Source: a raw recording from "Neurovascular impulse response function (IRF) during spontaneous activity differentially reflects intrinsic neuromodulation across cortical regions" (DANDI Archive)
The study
The authors use widefield imaging of dorsal cortex in awake, head-fixed mice to ask how spontaneous neuronal activity relates to haemodynamics, and whether neuromodulators matter. Pupil, whisking and body movement track arousal.

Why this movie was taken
It is one of many resting-state recordings across mice, not chosen for its content; no stimulus is given. Female Thy1-jRGECO1a mouse Thy1_302 has a cannula and a window over one hemisphere, anterior up. Left: population neuronal calcium (jRGECO1a). Middle: norepinephrine (GRAB-NE). Right: total haemoglobin, i.e. blood volume, from reflectance. All show the same field as change from each pixel's clip median (brighter is more); single cells are not resolved. The 54 s excerpt has 181 frames, 0.3 s apart; every second norepinephrine and haemoglobin frame is interpolated. Ranges, black to white: calcium -4.5 to +9.2%, GRAB -3.0 to +3.5%, haemoglobin -2.9 to +5.4 µM. Fluorescence is haemoglobin-corrected, but vessel artefacts can remain; motion and bleaching were not corrected for the clip. Spatial scale is not recorded. Separately recorded: pupil peaks at 24-26 and 42-44 s; strongest body movement at 34-38 and 40-48 s; strongest whisking at 44-50 s.

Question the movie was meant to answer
How do calcium, norepinephrine and blood volume vary over space and time during spontaneous activity, and how do they relate to each other and to arousal?

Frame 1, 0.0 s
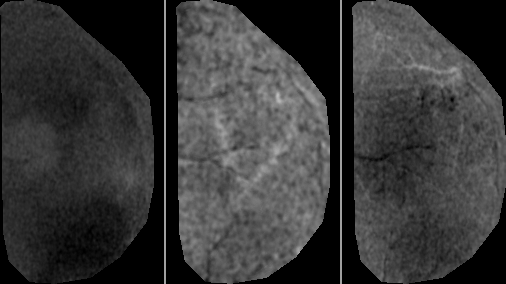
In this awake cortex, neurons, noradrenergic axons and blood vessels share the same tissue. Thy1-driven jRGECO1a reports calcium entry mainly in excitatory neurons, pooled over cell bodies and neuropil. GRAB-NE reports extracellular norepinephrine, released largely by locus coeruleus axons that branch widely across cortex. In other work, active neurons dilate arterioles, raising local blood volume about a second or more later, while norepinephrine can constrict vessels and also change neuronal excitability. With no stimulus, the recording asks how these signals covary as arousal drifts.

The cortex starts in a fairly quiet, regionally uneven state. Population calcium is mostly below its clip median, lowest in posterior-lateral, probably visual, cortex and slightly higher in a medial patch midway along the hemisphere and near the lateral edge. Norepinephrine is near its median without a clear regional peak; dark medial lines follow vessels and probably reflect residual blood absorption or motion, while a faint bright outline in lateral cortex follows no vessel and cannot yet be called release. Blood volume is modestly raised anteriorly, including along one branching surface vessel, but low in central cortex, where another vessel is below its median. The anterior blood has no matching calcium rise now, so it may be left over from earlier activity, though one frame cannot show this.

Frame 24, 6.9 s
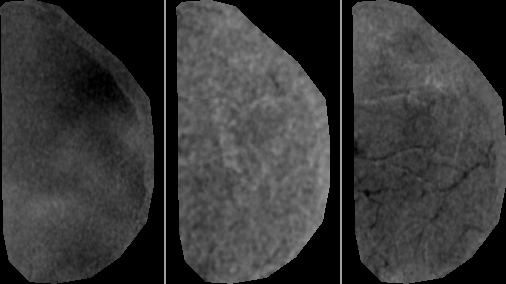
Excitatory populations are switching activity region by region, within about a second, rather than rising together. Posterior cortex falls deeper still at 0.6 s while a lateral patch, probably somatosensory, switches on and peaks at 0.9 s; by 1.5 s the patch is gone and posterior calcium has recovered. Lateral foci return at 3.0-3.3 s, the posterior margin peaks at 3.6 s, and posterior cortex then collapses within 0.3 s and refills by 4.5-4.8 s. By 6.9 s anterior-lateral cortex is lowest while a medial band further back is relatively active. Shifting thalamocortical and corticocortical drive probably underlies this in a quiet mouse, before the first recorded pupil peak.

Norepinephrine shows no convincing release: GRAB-NE dips across the whole field at 0.6, 1.8-2.4 and 4.2 s and recovers each time within about a second. Paired light and dark vessel edges mark tissue movement at several of these moments, so the dips are unreliable. Blood volume swings up and down broadly between about 1 and 6 s, so no slow dilation following the posterior calcium rises can be picked out. By 6.9 s central and posterior surface vessels sit below their median while anterior cortex stays slightly fuller, perhaps from reduced vessel calibre, though displacement could contribute.

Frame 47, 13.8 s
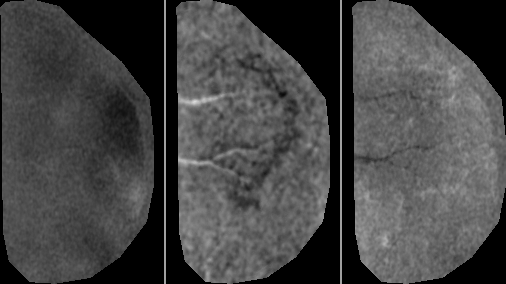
Excitatory populations keep trading activity between regions. A small medial patch midway back is active at 7.8-8.1 s. At 8.7 s a broad lateral band surges and within 0.3 s collapses into a deep trough, leaving a compact posterior-lateral focus. Medial patches and posterior cortex, probably visual, rise together at 10.2 s, then posterior-lateral cortex leads a wider rise at 10.8 s. The same posterior-lateral area is active again at 12.0-12.6 s beside a quiet lateral area, and that contrast persists, further lateral, at 13.8 s, so adjoining areas probably receive different drive.

Blood volume instead swings almost hemisphere-wide: lowest at 9.0 and 12.6 s, high at 10.2 and 13.8 s. The 10.2 s calcium rise is regional and coincides with high blood volume, so local neurovascular coupling alone does not explain these swings. Shared vascular tone, blood pressure or undersampled breathing may contribute.

Norepinephrine release remains unproven. A lateral loop in GRAB-NE, which follows no blood vessel, is bright when blood is low at 9.0 and 12.6 s and dark when it is high at 10.2 and 13.8 s, as uncorrected haemoglobin absorption over unevenly labelled tissue would produce. The medial vessels, perhaps veins, brighten in GRAB-NE as their haemoglobin signal dips at 13.8 s.

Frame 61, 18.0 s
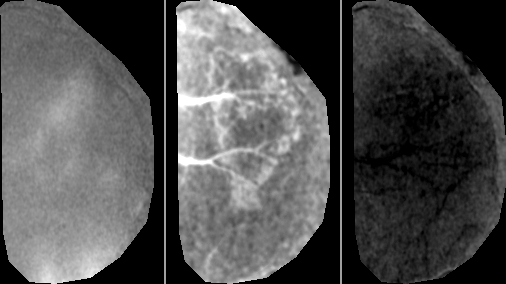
Excitatory populations move from alternating regional activity to brief broader rises. Calcium climbs over most of the hemisphere at 14.4 s, most at the posterior margin and in medial-central cortex and least in lateral cortex; by 15.3 s this reverses, with lateral cortex active and posterior cortex low. After a mostly weak, patchy interval, calcium rises across the hemisphere at 18.0 s, strongest in an oblique anterior-central band and at the posterior margin. These regions do not follow vessels, so shared drive to neurons probably contributes.

Blood volume does not rise where calcium did at 14.4 s: it falls by 15.3-15.9 s, recovers above its median by 16.8 s, then drops steeply between 17.4 and 18.0 s, especially in central cortex and surface vessels. That is abrupt for norepinephrine-driven constriction; a pressure change, brain displacement or both could contribute.

GRAB-NE rises with this drop, including between vessels, so a norepinephrine surge is possible. However, bright vessels and the lateral loop mirror the blood loss and dark patches appear at the anterior-lateral edge, so haemoglobin absorption or motion may inflate it. A rise outlasting the blood dip would better support release.

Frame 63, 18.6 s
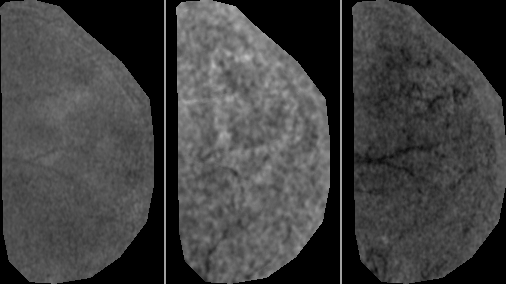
Excitatory populations drop out of the broad rise within 0.6 s, leaving calcium near its median and only a faint patch of the anterior-central band. At 18.3 s, lateral and posterior-lateral patches briefly stand out, so regional drive is still shifting as the broad component fades. Because that component falls along with GRAB-NE while blood volume rebounds, it may include incomplete haemoglobin correction or motion as well as reduced neuronal drive.

The GRAB-NE rise does not outlast the steep part of the blood dip: tissue returns near its median and the bright vessel pattern almost vanishes. That argues against a sustained norepinephrine surge at 18.0 s, although a small release could be hidden.

Blood volume recovers quickly but incompletely, with the medial branching vessels still below their median. This rebound probably reflects pressure or displacement reversing; it is early for dilation driven by the 18.0 s calcium rise. Those vessels lose GRAB-NE brightness while their blood remains low, so haemoglobin absorption alone does not explain the earlier pattern.

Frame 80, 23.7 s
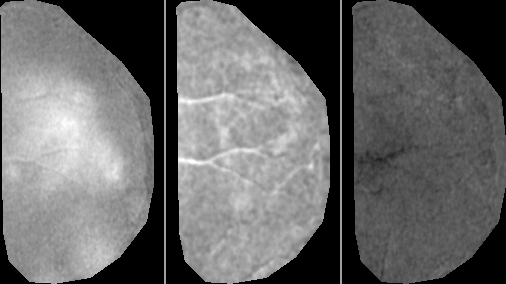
Excitatory populations pass through a deep trough into the strongest broad activation so far. By 20.4 s activity narrows to a lateral patch, probably somatosensory, while posterior calcium falls. The patch does not hold: at 20.7 s a posterior-lateral focus is active instead, and at 21.0 s only the lateral edge is, as central cortex reaches its lowest level. By 21.9 s calcium is low throughout. Calcium recovers by 22.8 s, then surges in a central arc and at the posterior margin by 23.7 s. Strong shared drive after a quiet interval probably produces this.

Norepinephrine release is now more plausible: GRAB-NE rises between vessels from 22.8 to 23.4 s, just before the 24-26 s pupil peak, and stays up while blood remains near its median, so absorption alone does not explain it. In other mice noradrenergic axons lead pupil dilation by about a second [PMC5105162]. A smaller rise at 20.4 s came with falling blood and the loop and did not last. Vessel brightness remains suspect because paired edges mark movement at 21.9-22.8 s.

Blood volume reaches a trough at 21.0 s, rebounds by 22.8 s, then slips near or below its median as calcium surges. Dilation from this surge, if any, would come later.

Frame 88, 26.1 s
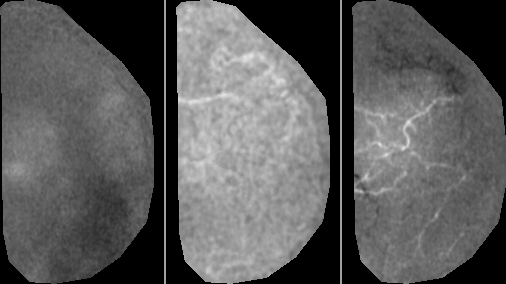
Excitatory populations carry the surge through two peaks with only a partial dip between them. The central arc weakens by 24.6 s, then a medial-central focus and the posterior margin surge, the focus reaching the clip's upper display limit by 25.2 s. Calcium collapses by 26.1 s, lowest posterior-laterally, so shared drive is probably withdrawn.

Norepinephrine release now has its best support. During the pupil peak, GRAB-NE climbs about 2% above its median hemisphere-wide, strongest anterior-medially by 25.2 s, and tissue stays above its median at 26.1 s although calcium has fallen and blood recovered. Absorption should then dim it. It is still not proof: in a control recording from another mouse, a sensor unable to respond to norepinephrine brightened almost as much around pupil dilation. Displaced edges at 24.6 and 25.2 s also make the peak size uncertain.

Arterioles probably dilate after the surge: one branch fills from 24.9 s, and by 25.8-26.1 s a connected tree brightens across central cortex, about a second after the second calcium peak. This is the first clear fit to neurovascular coupling. Anterior cortex, less active, loses a little blood instead; norepinephrine constriction or displacement could explain that. The bright anterior outline in GRAB-NE there follows no vessel, so it is probably residual absorption over unevenly labelled tissue.

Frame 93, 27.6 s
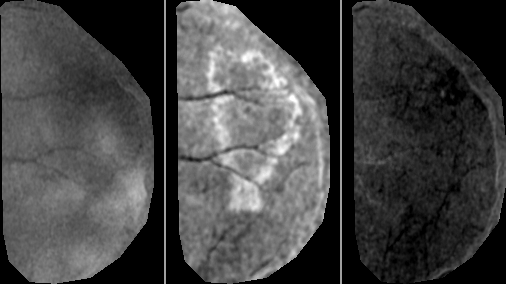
Excitatory populations reactivate from a deep, uneven trough. At 27.0 s anterior-lateral and posterior cortex are very low while a small posterior-lateral focus switches on. By 27.3 s calcium rises broadly and the focus strengthens; at 27.6 s activity is fading but persists near the lateral margin. Local recruitment before shared drive probably explains this, since the focus matches no vessel, although dark vessel lines may contaminate the broad rise.

Arteriolar filling lasts only about a second beyond 26.1 s: the central tree stays full at 26.4 s, fades by 27.0 s, then blood volume falls across cortex. Following the GRAB-NE peak by about two seconds, this could be delayed noradrenergic constriction, but equally deep hemisphere-wide drops came at 12.6, 18.0 and 21.0 s without such a peak. A recurring pressure or tone change, undersampled breathing or displacement therefore explains it at least as well.

GRAB-NE between vessels slips back by 26.4-26.7 s, consistent with release ending after the pupil peak. The lateral loop then brightens as blood empties. It does not follow the filled arterioles, but it brightens whenever blood falls across cortex, so it probably marks tissue where absorption is poorly corrected, not local release; its strength here suggests motion adds to it.

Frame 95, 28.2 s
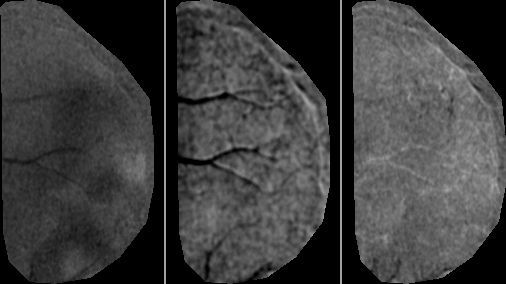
Excitatory populations split by region as the brief reactivation ends. At 27.9 s posterior-lateral calcium stays high in a band reaching medially, while posterior cortex just behind it, probably visual, drops sharply. By 28.2 s the posterior trough has refilled about halfway around a small focus and only a weaker lateral patch remains, with most cortex still below its median. A sharp border between neighbouring areas, with no matching border in the blood signal, suggests that they receive different drive.

Blood volume rises from well below to above its median across the hemisphere by 28.2 s, including the medial branching vessels. This reversal within 0.6 s argues further against noradrenergic constriction as the cause of the preceding fall; pressure, undersampled breathing or displacement fits better. The broad calcium rise at 27.3 s might add some dilation, but the refilling does not follow its regional pattern.

GRAB-NE falls below its median as the medial vessels darken and the loop vanishes. This mirrors the blood rise, so residual absorption or motion probably contributes, and norepinephrine clearance cannot be isolated.

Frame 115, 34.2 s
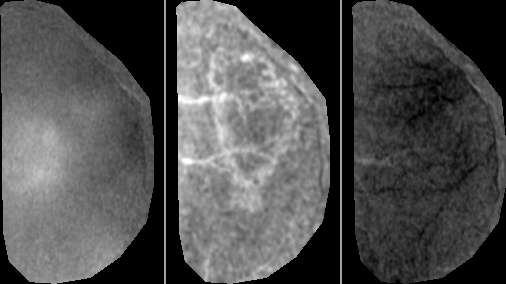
Excitatory populations end a quiet interval with a strong medial-central surge as body movement begins, so movement-related drive is probably recruiting them. Beforehand, posterior cortex, probably visual, sinks twice, at 30.3 s and more deeply at 31.2 s, partly recovering between, while lateral foci switch on at 30.6-30.9 s. Lateral cortex is quiet at 31.5 s but active again at 33.9 s, just before the surge. No matching blood border appears, so drive is probably withdrawn locally.

Norepinephrine is probably released with the surge: GRAB-NE rises hemisphere-wide between vessels at 34.2 s. Low blood may inflate it, but the medial vessels brighten although their own blood is not depleted. The loop is bright at 31.8 and 34.2 s and dark at 33.0 s, opposite to blood, as residual absorption would make it.

Blood volume peaks broadly at 28.8 s. The lower medial trunk then fills, one to two seconds after the central arterioles did, and stays full once they have emptied, as a vein draining that territory would. Anterior and lateral, probably arterial, branches lose blood by 31.2-31.8 s, refill by 33.0 s and empty again by 34.2 s. The trunk's sparing supports arteriolar constriction over uniform displacement. The first loss precedes any clear norepinephrine rise, so another vasomotor or pressure influence probably contributes.

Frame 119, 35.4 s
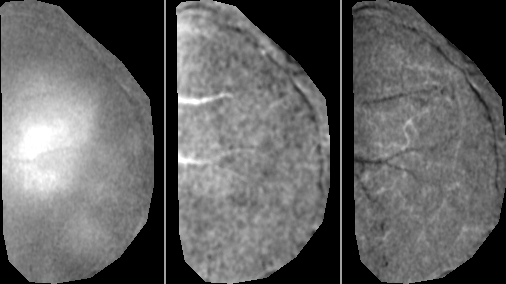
Excitatory populations turn the first surge into a stronger second pulse while body movement is high. Medial-central calcium persists at 34.5 s beside quiet lateral cortex, weakens by 34.8 s, then climbs quickly and spreads anterolaterally, reaching the upper display limit by 35.4 s. Movement-related input, probably amplified by local excitatory circuits, could drive it. The apparent split into two foci is uncertain because a dark vessel crosses between them.

Lateral and central arterioles refill: a tortuous branch brightens beside the focus by 35.4 s, about a second after the first pulse, as neurovascular coupling predicts. Finer branches also fill outside the focus, so relief of the earlier constriction or a pressure rise probably contributes. The medial, probably venous, trunk loses blood abruptly by 34.8 s as movement begins. In other awake mice, blood volume in large midline draining veins falls early in locomotion, before cortical vessels fill [PMC11931294]; displacement could add to it here.

GRAB-NE between vessels eases only slightly while calcium grows, staying well above its level before movement, and the loop vanishes as blood returns. Returning blood should dim the signal, so norepinephrine probably stays somewhat raised, although low blood may have exaggerated the 34.2 s peak. An anterior-medial rise remains, but shifted edges there make release uncertain.

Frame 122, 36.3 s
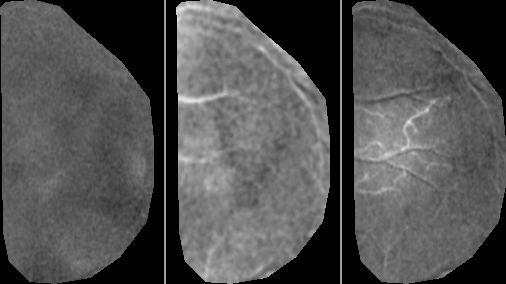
Excitatory populations end the second pulse within a second, although body movement remains high, so the strong drive was transient. The main medial-central focus fades first while the one just behind it lingers to 36.0 s, supporting two separately driven populations rather than one split by a vessel. By 36.3 s calcium is near its median over most of the cortex, apart from a small lateral-edge patch.

As calcium falls, arterioles fill across the same central territory: the tortuous branch and its neighbours brighten by 36.0 s, with diffuse filling between them. They stay full at 36.3 s while anterior blood declines. Some filling reaches the whole hemisphere at 36.0 s, but it is about twice as strong centrally, so local dilation is the clearest fit yet to neurovascular coupling, added to a broader rise. Paired edges on medial vessels still indicate displacement.

GRAB-NE darkens along the loop while blood is high, then rises anteriorly as blood drops, so absorption may contribute. A medial patch near the lingering focus persists after calcium fades; local norepinephrine is possible but unproven.

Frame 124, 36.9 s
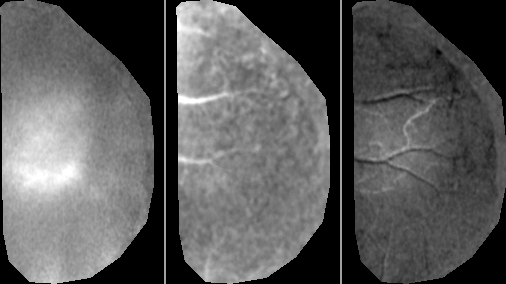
Excitatory populations fire a third strong pulse while body movement continues, again after a lull of under a second. Calcium first rises diffusely across medial-central cortex at 36.6 s, then by 36.9 s concentrates in a transverse band at the back of this territory, reaching the upper display limit. The band lies near the focus that lingered at 36.0 s and follows no vessel, so broad movement-related input is probably amplified by a local circuit. Lateral cortex joins weakly, and its edge patch fades.

Central arterioles stay fuller than surrounding cortex but are fading, as expected of dilation left over from the second pulse; the third is too recent to explain it. Blood falls steeply in anterior and lateral cortex and in the medial, probably venous, vessels, so constriction or lower pressure may be acting outside the dilated territory.

GRAB-NE stays raised anterior-medially, where norepinephrine release is possible, but low blood could inflate it. The lateral loop, dark at 36.0 s while blood was high, fades as blood falls, again as residual absorption would predict.

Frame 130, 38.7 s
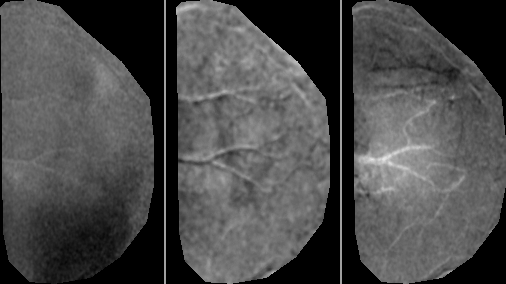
Excitatory populations sustain the third pulse for just over a second, then wind down as body movement ends. The rear band persists to 37.5 s while an anterior focus and a lateral satellite join it; at 38.1 s a compact medial focus is still strong and the whole hemisphere remains above its median. By 38.4 s calcium is fading, and posterior, probably visual, cortex then drops sharply between 38.4 and 38.7 s. No matching blood border appears, so excitatory drive is probably withdrawn or inhibited there.

Central vessels refill from 37.5 s and stay full through 38.7 s, about one to one and a half seconds after the pulse began, again fitting neurovascular coupling. Branches running into the less active posterior-lateral cortex also fill, perhaps by dilation conducted along vessel walls, while anterior cortex stays depleted. The medial trunk brightens last, by 38.4 s, after the arterioles have been full for about half a second and as they begin to fade; that order fits a vein filling from the dilated bed.

GRAB-NE loses its anterior-medial elevation by 38.1-38.4 s although blood there stays low, consistent with norepinephrine clearance. Dark central patches accompany the filling and probably include absorption; paired vessel edges still mark displacement.

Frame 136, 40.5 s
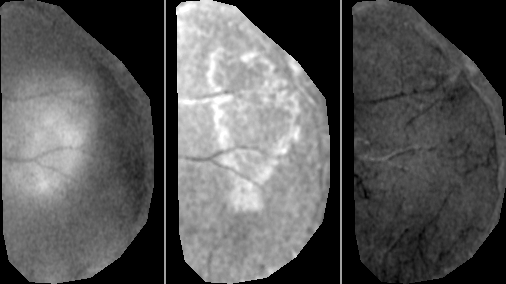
Excitatory populations move from a quiet interval into a strong medial-central surge as the second movement bout begins. Posterior-lateral calcium drops again at 39.3 s; by 39.9 s a compact focus just anterior to this trough switches on while anterior-lateral cortex falls deeply. By 40.5 s the surge is bright in central and rear cortex, with a dark vessel crossing between, and has a sharp lateral border unmatched in the blood signal, so movement-related drive is probably regional, with lateral cortex left out or inhibited.

Norepinephrine is probably released hemisphere-wide between 39.6 and 40.2 s, strongest anterior-medially, before the 42-44 s pupil peak. Interpolation prevents ordering its onset against calcium. Low blood may inflate it, but posterior blood was already low at 39.6 s without a GRAB-NE rise. The loop and its posterior patch brighten too; they follow no vessel, so uneven sensor expression or correction is likely there.

Central dilation fades as expected without renewed calcium, then blood falls almost everywhere. The smooth medial trunk stays full at 39.0-39.6 s after the arterioles have emptied, as a vein would while draining them. Posterior branches empty before clear release, so constriction by norepinephrine could only add later.

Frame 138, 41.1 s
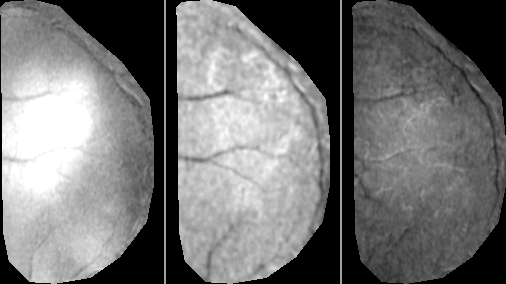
Excitatory populations turn the surge into the most extensive strong activation so far. By 40.8 s medial-central calcium reaches the upper display limit, hiding its true peak. By 41.1 s the anterior part weakens slightly while the rear focus grows and a posterior-lateral patch, probably visual, joins. Movement-related drive, amplified by recurrent excitation, probably recruits the core first. Lateral cortex rises from its trough but stays least active, so its earlier exclusion was only temporary.

The medial trunk loses blood by 40.8 s, early in the movement bout as in the first one, as draining veins do at locomotion onset in other mice [PMC11931294]. Central arterioles begin refilling at 41.1 s: the tortuous branch and finer neighbours brighten within the active territory, roughly a second after calcium rose there, as in earlier pulses. Anterior cortex stays depleted, so local dilation is more likely than a general pressure rise, although interpolation blurs its onset.

Norepinephrine probably remains elevated ahead of the pupil peak, because tissue GRAB-NE stays above its median while central blood returns, which should dim it. The loop fades and paired edges along the lateral rim vessel mark displacement, so the amount released is uncertain.

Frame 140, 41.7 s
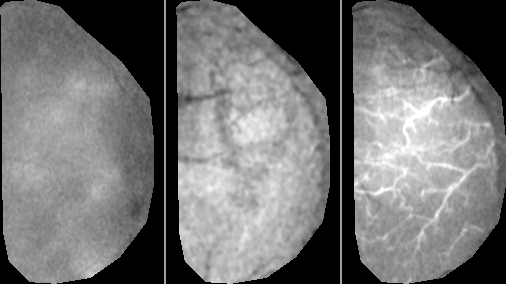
Arterioles dilate through the most complete tree seen so far while the excitatory surge that probably triggered it subsides. The tortuous central branch fills first. By 41.7 s, branches running medially and toward the lateral and posterior margins have joined it, about a second after calcium neared its peak, and blood has risen over the whole hemisphere. Diffuse filling is strongest in the previously active core, as neurovascular coupling predicts. Dilation conducted along vessel walls may explain filling where calcium rose less. The smooth medial trunks do not stand out with this tree, as expected if they are veins that fill later.

Excitatory populations still hold much of the medial-central surge at 41.4 s, now joined by a compact, equally strong focus further lateral, probably in somatosensory or neighbouring parietal cortex. By 41.7 s calcium has roughly halved from its peak and lost its sharp foci, so the strongest drive has passed although body movement continues.

Norepinephrine probably remains raised just before the pupil peak: GRAB-NE dims anteriorly but stays above its median over much of central and posterior cortex despite returning blood. Dark central bands may reflect absorption. The patch inside the loop brightens as the loop darkens, so imperfect haemoglobin correction makes it unreliable as local release.

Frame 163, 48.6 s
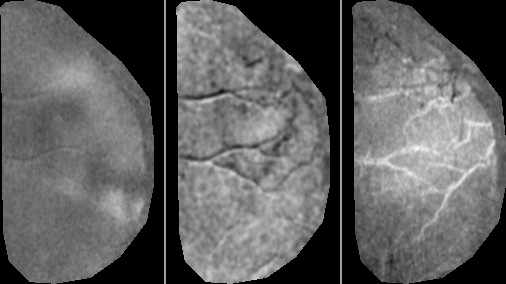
Blood volume reaches the largest peak so far. Arterioles and tissue fill hemisphere-wide, most in central cortex, peaking at 42.0-42.6 s about a second after the strongest calcium surge. Blood then drains by 44.4 s, most from anterior and posterior cortex, but its mean stays above the median through 48.6 s.

Excitatory activity falls near its median at 42.3 s, then medial-central and posterior cortex reactivate, peaking at 43.5-43.8 s as a broad rise. Activity shifts to a lateral band at 44.1 s, as strong whisking begins. Sensory input to lateral, probably whisker somatosensory, cortex could drive this. The band flares again at 45.3-45.6 s, gives way to a rear-central patch at 45.9-46.2 s, returns at 47.1-47.4 s, then leaves anterior-lateral and posterior-lateral foci at 48.6 s. Continued whisking therefore does not hold one area active. Lateral vessels fill modestly by 45.0 s while anterior blood stays low, and more strongly by 48.0 s, each about a second after the lateral band, as local coupling predicts.

Norepinephrine probably stays raised through the pupil peak: GRAB-NE is high despite full vessels, peaks again at 43.8 s, then falls by 45.0 s with little change in blood, so clearance is likely. The loop is dark while blood is high, and paired medial vessel edges mark displacement at 48.6 s.

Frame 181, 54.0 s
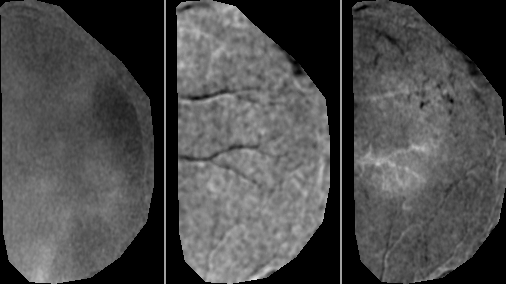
Excitatory populations return from whisking-associated lateral activity to weaker medial-central activity as strong whisking ends. A lateral band at 49.5 s gives way to anterior-central and rear-medial patches by 50.4-51.3 s, with brief posterior-margin activity at 51.6 s. The rear patch peaks at 52.5 s, posterior cortex dips at 52.8 s, and by 54.0 s lateral cortex is quiet while the posterior-medial margin is active.

Arterioles stay widely filled to about 51 s, including lateral branches, then blood drains, steeply in anterior cortex by 52.2 s. A rear-medial territory stays fuller than its surroundings to 54.0 s, though fading, and overlaps the calcium patch, so local dilation probably outlasts neuronal drive there. The branching medial vessels stay full with it and are probably the veins draining it.

GRAB-NE climbs from about 51 s and is high between vessels at 52.2-53.4 s without a listed pupil peak. Norepinephrine release is possible, but anterior blood loss and reversed vessel edges could inflate it; the signal then falls by 54.0 s although anterior blood stays low, consistent with clearance or motion. The loop darkens while blood is high, again favouring residual absorption.

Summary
In this awake cortex, excitatory populations shifted activity between regions while vessels responded to both local neurons and widespread influences. Until about 17 s, calcium mostly alternated among medial, lateral and posterior cortex. Blood volume swung almost hemisphere-wide about every 3 s, until about 34 s. Broad activation at 18.0 s faded within 0.6 s; a stronger surge at 23.7-25.5 s accompanied the first pupil peak and a probable norepinephrine rise. Body movement brought three medial-central calcium pulses (34.2, 35.4, 36.9-38.1 s), then the largest surge at 40.8-41.1 s. Arterioles in or near active territory filled about a second after calcium, at 25.8-26.4, 36.0 and 37.8-38.4 s; the last surge was followed by the largest blood rise of the clip, hemisphere-wide but centred on the active core (42.0-42.6 s). Medial trunks, probably veins, filled after the arterioles and lost blood as movement began (34.8, 40.8 s). During strong whisking, activity moved laterally in bouts (44.1-49.5 s) with modest lateral filling, while blood stayed raised to about 51 s. Activity then weakened, and a rear-medial territory stayed fuller to 54.0 s.

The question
The movie answers partly. Calcium is regional and changes within a second; the strongest surges fall near movement or pupil peaks, although activity also shifts at rest. Blood volume combines delayed local filling (36.0, 42.0 s) with broad swings that local calcium does not explain (10.2-13.8, 27.6-28.2 s). GRAB-NE is more hemisphere-wide. It is high around the first pupil peak (23.4-26.1 s), moderately raised during the first movement bout (34.2-38 s), and high again from before the second pupil peak to 44.5 s, when blood is full and absorption should dim it. Averaged over 2 s, calcium and GRAB-NE both rise and fall with the pupil (r about 0.8). In other mice noradrenergic axons lead pupil dilation by about a second [PMC5105162], so release is likely. However, in a control mouse a sensor unable to respond to norepinephrine also followed the pupil and rose by almost 2%, so the size of true release is unknown. Blood often falls as GRAB-NE rises (34.2, 40.5 s), but similar falls occur without it. One short clip cannot establish causes.

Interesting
1. Medial-central cortex fires in pulses separated by lulls of a second or less during continuing movement, with shifting foci (34.2-38.1 s). Recurrent excitation followed by inhibition may chop sustained drive into bursts. The pulsing is fairly certain; the mechanism is a guess. Test: align many bouts to individual movements, then silence thalamic input or local interneurons.

2. Neighbouring cortex can fall silent behind sharp borders unmatched in blood, as in lateral cortex at 40.5 s and posterior cortex at 27.9 s. This could be withdrawn input or active inhibition. I am moderately confident it is neuronal. Test: map areas with sensory stimuli and image interneurons.

3. GRAB-NE repeatedly shows the same loop and posterior patch, which follow no vessel. The loop brightens as blood falls and darkens as it rises (27.6, 42.0 s), and recurs in another recording of this mouse, so it is very probably poorly corrected haemoglobin absorption, perhaps where sensor expression is uneven, rather than local release. Test: compare it with the raw baseline fluorescence map, and image a ligand-insensitive sensor in the same cortex.

